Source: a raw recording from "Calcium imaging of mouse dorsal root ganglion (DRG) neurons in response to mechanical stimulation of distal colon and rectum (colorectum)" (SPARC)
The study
The authors remove mouse colorectum with its spinal nerves and dorsal root ganglia (DRGs, T12 to S1), keep them alive in 32–34°C Krebs solution, and record which DRG neurons respond to mechanical and chemical stimulation of the colorectum.

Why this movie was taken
It is one of many recordings made to characterise colorectal sensory neurons and locate them across DRGs. It shows the L5 DRG of mouse 20200917 (saline group). VGLUT2 sensory neurons express the calcium sensor GCaMP6f (brighter when calcium rises); only a small share of a ganglion's neurons serve the colon. The file name gives the stimulus as graded colorectal distension (steps from 15 to 60 mmHg); onset times are not recorded. "Lyr2" is unexplained, perhaps a focal layer. Left: widefield fluorescence, reduced in size. Right: the same field aligned, showing each spot's rise over baseline relative to its surroundings (black none, white 7%), lightly smoothed; it hides field-wide changes, and movement, focus shifts or debris can light it up. Rings or crescents there during tissue shifts are probably dust. The 175 frames are one in 7 of 1225, so brief events can be missed. Frame times and scale are unknown; complete recordings in this series last about 30–35 s.

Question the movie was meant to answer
Do any neurons in this ganglion change their calcium signal during colorectal distension, and if so, where and when?

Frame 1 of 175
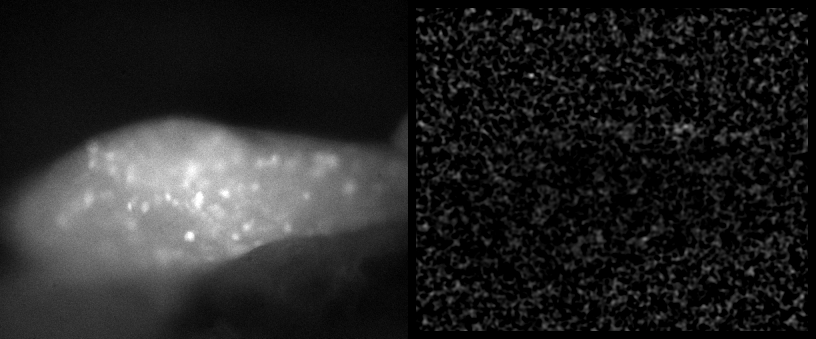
The L5 dorsal root ganglion holds the cell bodies of sensory neurons, each with one axon that splits, sending one branch to the periphery and the other to the spinal cord. In colorectal afferents, stretch of the gut wall opens mechanically gated channels in the endings and triggers spikes. When these spikes invade the soma, voltage-gated calcium channels open, and GCaMP6f in the VGLUT2 neurons brightens. In other work, the indicator rises within tens to hundreds of milliseconds and decays more slowly, so a firing afferent should stand out as a soma-sized flash. Stepped distension tests which neurons are coupled to the colon and, potentially, how much pressure each needs; in mice, L5 usually supplies few colonic afferents, so few or no responders would be unsurprising.

For now the ganglion appears to be at rest. Several dozen somata stand out from a diffuse glow of deeper, out-of-focus neurons, but their steady brightness probably reflects differences in sensor expression, resting calcium and depth, and doesn't show firing. The relative-change map contains mostly noise, and no soma rises clearly above it. One faint patch lies along the ganglion's upper margin, where slight tissue movement is likelier than a neuron responding.

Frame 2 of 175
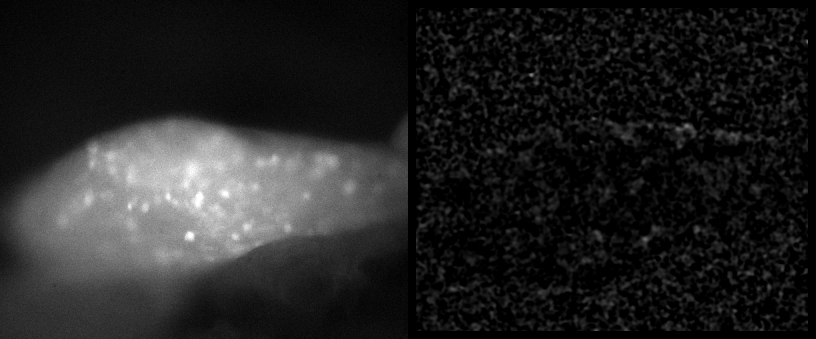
The ganglion's neurons still appear to be at rest, as no soma brightens convincingly and the same cells keep the same relative brightness. The faint signal along the upper margin now stretches into a broken band that follows the tissue edge across several cell widths. A firing afferent would fill its own soma, whereas a band tracing the boundary fits a slight shift or flexing of the ganglion, so this strengthens the earlier reading of movement.

Very weak marks, only about 1% above baseline, coincide with a few of the bright somata near the lower margin, including the brightest. They were already hinted at in the previous frame and have barely changed, so they could be small displacements of bright cells or slightly raised calcium; a clear rise confined to one soma would be needed to call a response. Because the distension onset is unknown, this quiet may simply precede the stimulus and doesn't yet show that these neurons are insensitive to stretch.

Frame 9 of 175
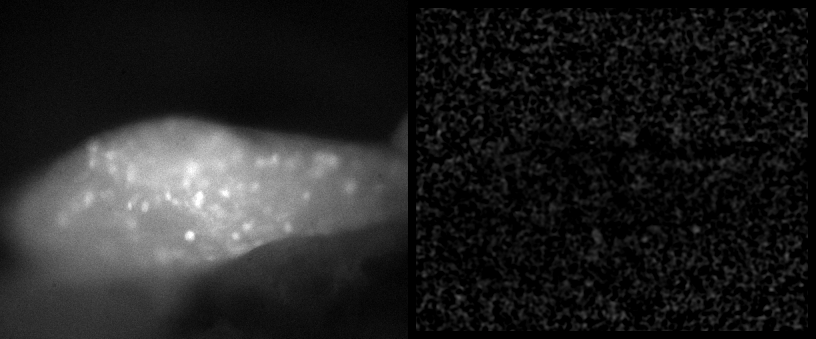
The L5 neurons remain quiet, but the whole ganglion is pulled into a new pose. It holds still until about frame 6, then between frames 7 and 9 turns by roughly a tenth of a degree and moves by about a twentieth of a soma width. The band along its upper margin fades through the turn, as a tissue edge would when it moves, with no matching soma brightening.

Slow drift would not be so abrupt. The other recording of this ganglion, in a different focal layer, makes the same turn at the same frames, so the movement is probably tied to the stimulus protocol. A first pressure step could tug the ganglion through its nerve, although the pressure itself isn't recorded.

The faint marks over bright somata near the lower margin persist at about 1%. None shows the quick rise expected of a spike burst, and most weaken as the ganglion turns. Bright, sharp-edged cells are where a small shift would leave most residue, so displacement is the likelier cause, although slightly raised calcium can't be excluded. At the series' usual length, less than two seconds have passed.

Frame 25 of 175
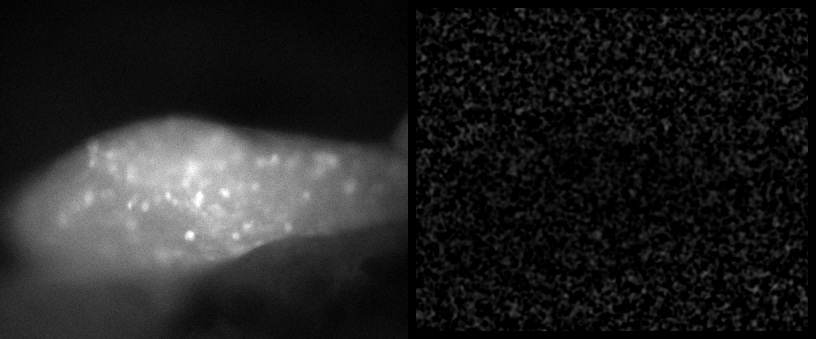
The L5 neurons stay silent while the ganglion is held in its new pose. From about frame 10 its orientation barely changes, and the last residue of the upper-margin band sinks into the noise. A sudden turn followed by a steady hold is what a maintained pull on the nerve would produce. If the turn marked a first, gentle distension step, about 3 s of it has recruited no visible neuron.

Of the faint marks over bright somata near the lower margin, the weaker ones lose much of their strength. The one at the brightest cell stays near 1% throughout, without the abrupt climb expected when a spike burst loads a soma with calcium. A small constant excess fits a cell that started slightly brighter and is fading slowly, by bleaching or by a decline in calcium, better than a response to the pull.

At the series' usual length, roughly 4-5 s have passed. Sparse firing or brief transients between the sampled frames could still go unseen.

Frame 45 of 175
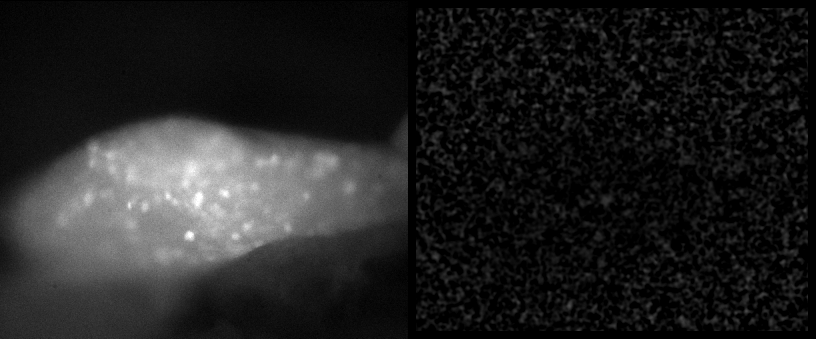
The L5 neurons stay quiet while the ganglion is released and pulled again. At frames 31-32 it turns partly back, holds for about eight sampled frames, then at frames 39-40 swings the other way, slightly beyond its earlier hold. The other recording of this ganglion repeats these moves frame for frame, so they are probably the end of one pressure step and the start of the next. In related work, colorectal distension is delivered by computer-controlled valves in graded 5 s steps [PMC6513768], close to the roughly 4-5 s spent in the first hold.

No soma brightens in step with either move. The weak mark at the brightest soma near the lower margin remains at about 1% until the second pull, then weakens. At the end, a similarly faint patch lies over the bright somata in the middle of the ganglion; it coincides with a brief jump of the tissue, so displacement is likelier than a calcium rise.

At the series' usual length, roughly 8-9 s have passed, and the pressure reached so far has probably driven no detectable calcium rise in the neurons in view.

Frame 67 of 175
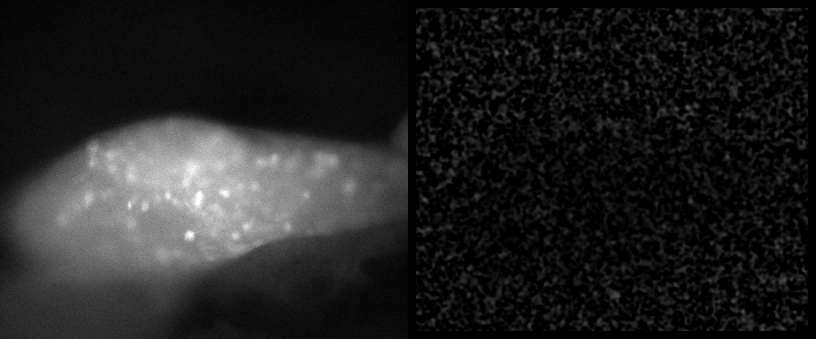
The L5 neurons remain quiet through what is probably a second distension step. The ganglion stays in its pulled pose until about frame 63, then turns partly back at frames 64-65. This hold is as long as the first, which fits a programmed stimulus better than drift or bath flow.

No soma rises during the hold or at the release. The faint patch over the mid-ganglion somata fades within several frames, and the weak mark at the brightest soma near the lower margin declines to little above the noise, leaving no candidate responder. A faint spot late in the interval lies in the dim region beyond the ganglion's lower edge, away from any visible soma, so it isn't evidence of neuronal activity.

At the series' usual length, roughly 11-13 s have passed. Any colonic afferents in view are probably still below threshold or firing too sparsely to load their somata detectably; equally, there may be none in this focal plane.

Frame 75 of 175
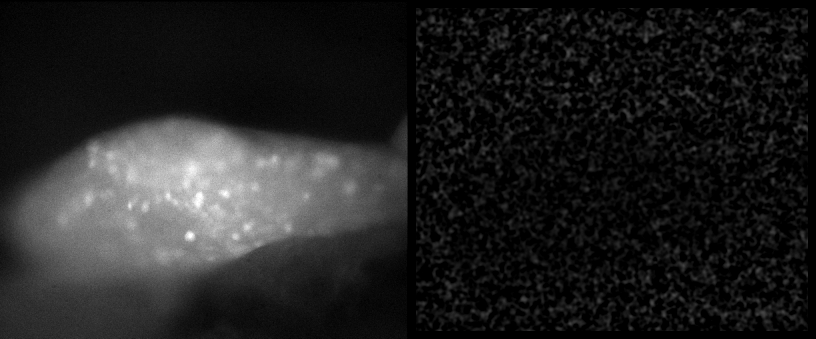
The ganglion is pulled a third time, and the L5 neurons stay quiet. It remains partly released until about frame 71, then turns back at frames 72-73. The very faint, diffuse smudge along the upper margin is present only in the released pose and disappears as the tissue moves. It follows the edge that lit up at the start and isn't confined to one soma, so displacement is the likely cause.

The bright cells keep their relative brightness through the pull. If these repeated moves are pressure steps, a third is now beginning after a release of about 1.5 s, and no visible soma has given the quick, sustained rise that a spike burst would produce. Only a frame or two of the new step has been sampled, too little to judge a slower recruitment.

At the series' usual length, roughly 13-15 s have passed.

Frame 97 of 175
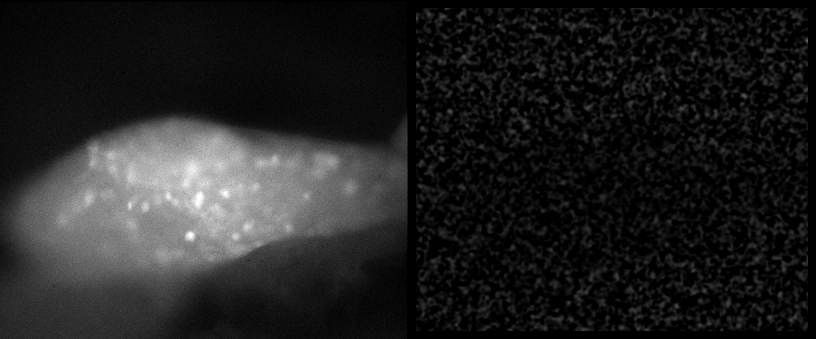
The L5 neurons remain quiet past the midpoint of the recording, although the ganglion is probably being pulled throughout. It keeps the pose taken at the start of this interval until about frame 97, displaced by about a tenth of a soma width from where the recording began. That is slightly farther than in the two earlier holds, as expected if pressure rises with each step. No soma brightens beyond the flicker during this hold.

This silence carries some weight. Compared with its immediate surroundings, a soma rising by 2% and staying there for about 2 s would nearly always stand out here, whereas a 1% rise would usually be missed. Glow from out-of-focus neurons dilutes a single cell's rise, and isolated spikes load little calcium into the soma.

At the series' usual length, roughly 17-19 s have passed. The lack of any responder during repeated pulls favours few or no colonic afferents in this focal plane, but high-threshold afferents could need stronger distension.

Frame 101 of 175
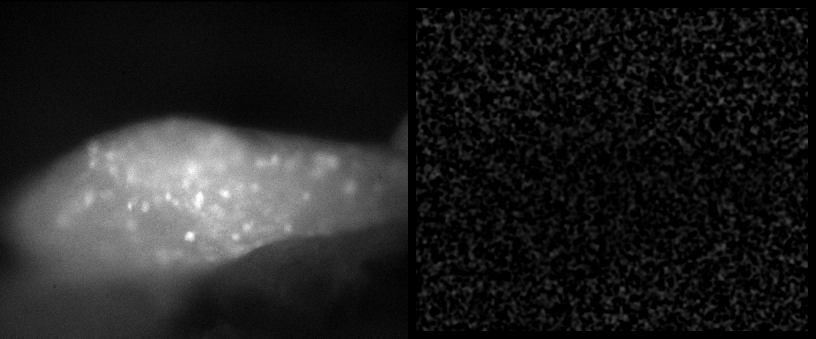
The L5 neurons show no calcium change as the ganglion is released again. At frames 97-98 it turns partly back, as it did after the two earlier holds, probably because the pressure falls. The bright somata keep their relative brightness, and the faint specks over the ganglion come and go or change place between neighbouring frames. A soma loaded with calcium by a spike burst should instead stay bright within its own outline for several sampled frames, because GCaMP6f decays more slowly than it rises.

This interval covers less than a second at the series' usual length, so it adds little. It does show that no visible neuron fires strongly at the end of the probable third step.

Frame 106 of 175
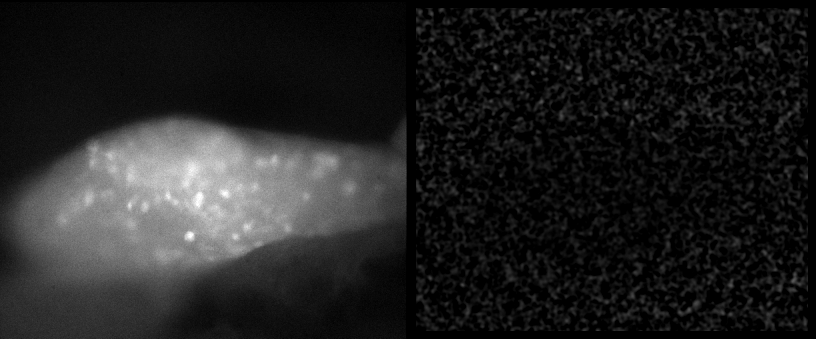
The ganglion receives its largest pull so far, and the L5 neurons still show no calcium response. It stays partly released until about frame 104, then at frames 105-106 swings farther than at any earlier step. This is the fourth such pull, evenly spaced from the others, as expected if the last step is the strongest. Only one or two sampled frames of it are in this interval.

The bright somata, including the brightest one near the lower margin, keep their relative brightness. The strongest relative-change flecks lie mostly in the dim surroundings beyond the ganglion, where a few photons' difference makes a large percentage change. One pinpoint beyond the upper margin brightens as the ganglion moves; it coincides with a fixed dark speck, probably dust, and there are no neurons there.

At roughly 18-21 s, any high-threshold afferents would have had little time to respond.

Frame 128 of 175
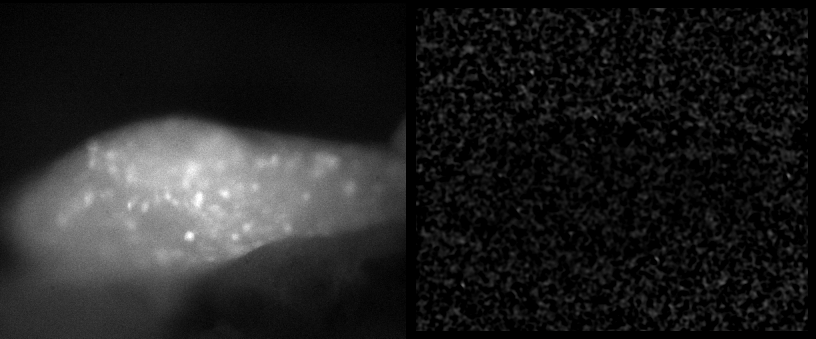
The L5 neurons still show no calcium response, although the ganglion is probably under its strongest pull. It holds one pose throughout, displaced toward its upper margin and tapered end by about a quarter of a soma width, more than twice as far as in the hold before. A thin, faint line returns along the rounded part of the upper margin, flickers weakly and has almost gone by the end, while the bright somata keep their relative brightness. The bright cells also look very slightly softer, which suggests that the pull changes their depth a little.

Pinpoint marks recur at fixed positions, some in the empty surroundings and one in the ganglion's tapered end. They are much smaller than a soma and coincide with dark specks that stay put while the tissue moves, so they are dust exposed by the movement.

The growing displacement over four evenly spaced pulls fits graded distension. If this was the highest pressure, about 4 s of it recruited no detectable afferent in this focal plane, even though the L5 colorectal afferents found in related work were all high-threshold [PMC6513768].

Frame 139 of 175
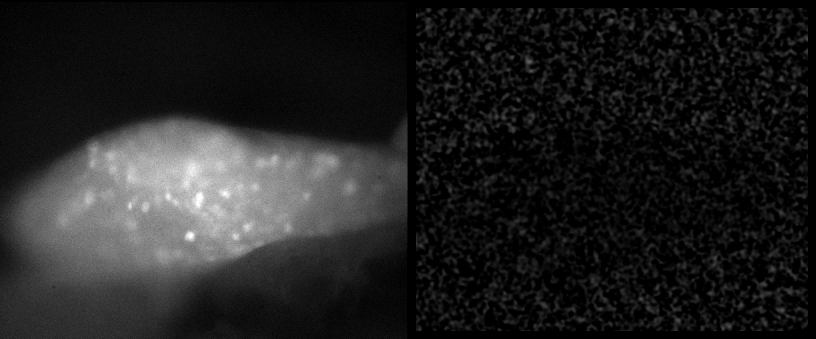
The L5 neurons still show no calcium response as the ganglion is released from its largest pull. At frames 129-131 it turns back sharply, and by the end it has lost about a third of its displacement. The faint line along the upper margin shows weakly once more just after the interval begins, then sinks into the noise. The dust-like pinpoints, including the one beyond the upper margin, fade over the same few sampled frames. Fading together in separate places, some outside the tissue, fits a shared mechanical cause; firing neurons would decay individually, within their own outlines.

The bright somata keep their relative brightness, including the brightest one near the lower margin. A small smudge at the end lies in the empty area beyond the upper margin, where there are no neurons to fire.

The pull lasted as long as each earlier one, probably ending the last pressure step. At the series' usual length, roughly 24-28 s have passed, and neither the step nor its release has driven a detectable rise in these neurons.

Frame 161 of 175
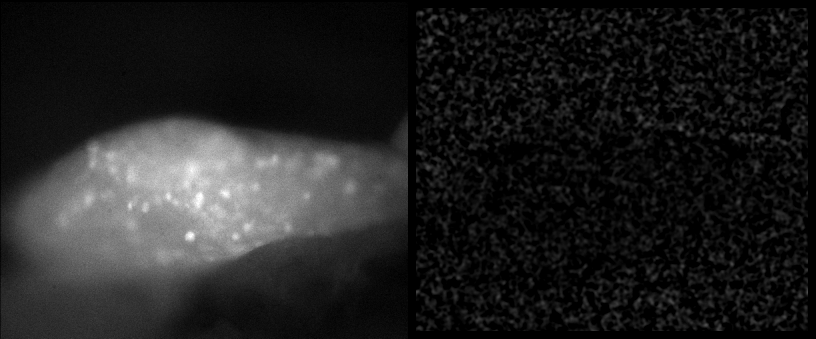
The L5 neurons still show no calcium response while the ganglion slowly turns. Unlike the abrupt moves before, this one takes about a dozen sampled frames, from about 140 to 152, then levels off. It brings the ganglion partway back to the orientation it had at the start. A thin, broken line emerges along the upper margin toward the tapered end and strengthens modestly, while the margin of the rounded part becomes a little darker. Gain on one stretch of edge and loss on another fits this turning; firing would fill individual somata.

The bright cells, including the brightest one near the lower margin, keep their relative brightness. So slow a move is unlikely to be another pressure step. It could be nerve and colon creeping back after distension or the colon wall contracting, but nothing here separates these. In the other recording of this ganglion, the turn also occurs, and one soma brightens there by about 7% from about frame 149; the matching place here, near the upper margin of the rounded part, stays flat.

At the series' usual length, roughly 28-32 s have passed.

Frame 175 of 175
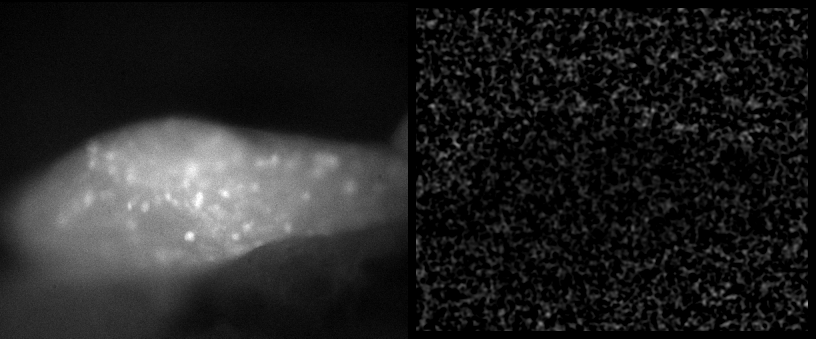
The L5 neurons end the recording without a detectable calcium response. The bright somata keep nearly the same relative brightness, and none rises within its own outline. The ganglion holds its late pose, and the broken line along the upper margin toward the tapered end persists weakly. Its brighter patches in the last frame come with stronger flecks everywhere, even where there is no tissue, probably because smoothing has fewer frames to average at the end, so they aren't late firing.

Across the movie, the repeated changes follow the ganglion's own movement: four evenly spaced, increasingly large pulls that probably mark the pressure steps. No soma followed any of them. The faint mark on the brightest cell only faded slowly, as expected if it bleached slightly faster than its surroundings, although a slow fall in calcium would look similar.

For the question asked, no neuron in view can be called a distension responder. That fits the sparse colonic supply expected from L5, but doesn't show that this ganglion lacks colonic afferents: they may lie outside this focal plane or fire too weakly or briefly to detect.

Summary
Colorectal afferents convert stretch of the gut wall into spikes. When spikes invade a soma in the dorsal root ganglion, calcium enters through voltage-gated channels and GCaMP6f brightens, so a responder should light up within its own outline and fade over several frames.

No L5 neuron in view did this between frames 1 and 175 (about 30-35 s at the series' usual length). The ganglion itself did move. It was pulled into a held pose four times, at about frames 8-31, 40-64, 73-97 and 106-130, each for 4-5 s with about 1.5 s of partial release between. The displacement grew from about a twentieth to a quarter of a soma width. It then turned slowly back from about frame 140 to 152. The lines along the upper margin and the dust-like pinpoints came and went with these moves. Faint marks over a few bright somata near the lower margin, about 1% above baseline at the start, faded; the brightest cell's lasted until about frame 70 and probably reflects slightly faster bleaching.

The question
No neuron visibly changed its calcium signal in a way that can be called a distension response, so there is no responder to locate or time. The stimulus can probably be timed, though. The other recording of this ganglion makes the same moves at the same frames, and distension recordings from two other mice show similarly spaced moves, whereas a shear-flow recording doesn't. The four pulls therefore probably mark the steps from 15 to 60 mmHg, although pressure wasn't recorded. The somata stayed flat through all of them, and a 2% rise lasting about 2 s would nearly always have shown.

The movie can't show that L5 lacks colonic afferents. Only one frame in seven is shown, other focal planes are unseen, and weak firing, brief transients or field-wide changes could be missed. In related work, L5 held 0.9% of colorectal afferents, all high-threshold [PMC6513768], so finding none is unsurprising.

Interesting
1. In the other recording of this ganglion, one soma brightened by about 7% from about frame 149 to 172, after the last probable step and during the slow return. The matching place here stayed flat, perhaps because the cell is out of focus or didn't fire this time. It might report the colon contracting after distension, but this is a guess. Repeating the steps in both layers with pressure and colon diameter recorded would test it.

2. The ganglion's movement grew with each probable step, most at the last. I'm fairly confident that it follows the stimulus protocol, less so that the pull runs through the nerve. Synchronised pressure recordings, repeated after anchoring the nerve, would test this. Such movement can mimic weak responses, so any candidate should be checked against it.

3. A few somata were persistently much brighter than their neighbours. They could express more sensor, lie nearer the focal plane, or hold higher resting calcium, perhaps from injury. Ratiometric or lifetime calcium imaging, a viability dye and staining for GCaMP would separate these. No soma showed a clear spontaneous transient either; nerve stimulation or high potassium would show whether these cells can respond.

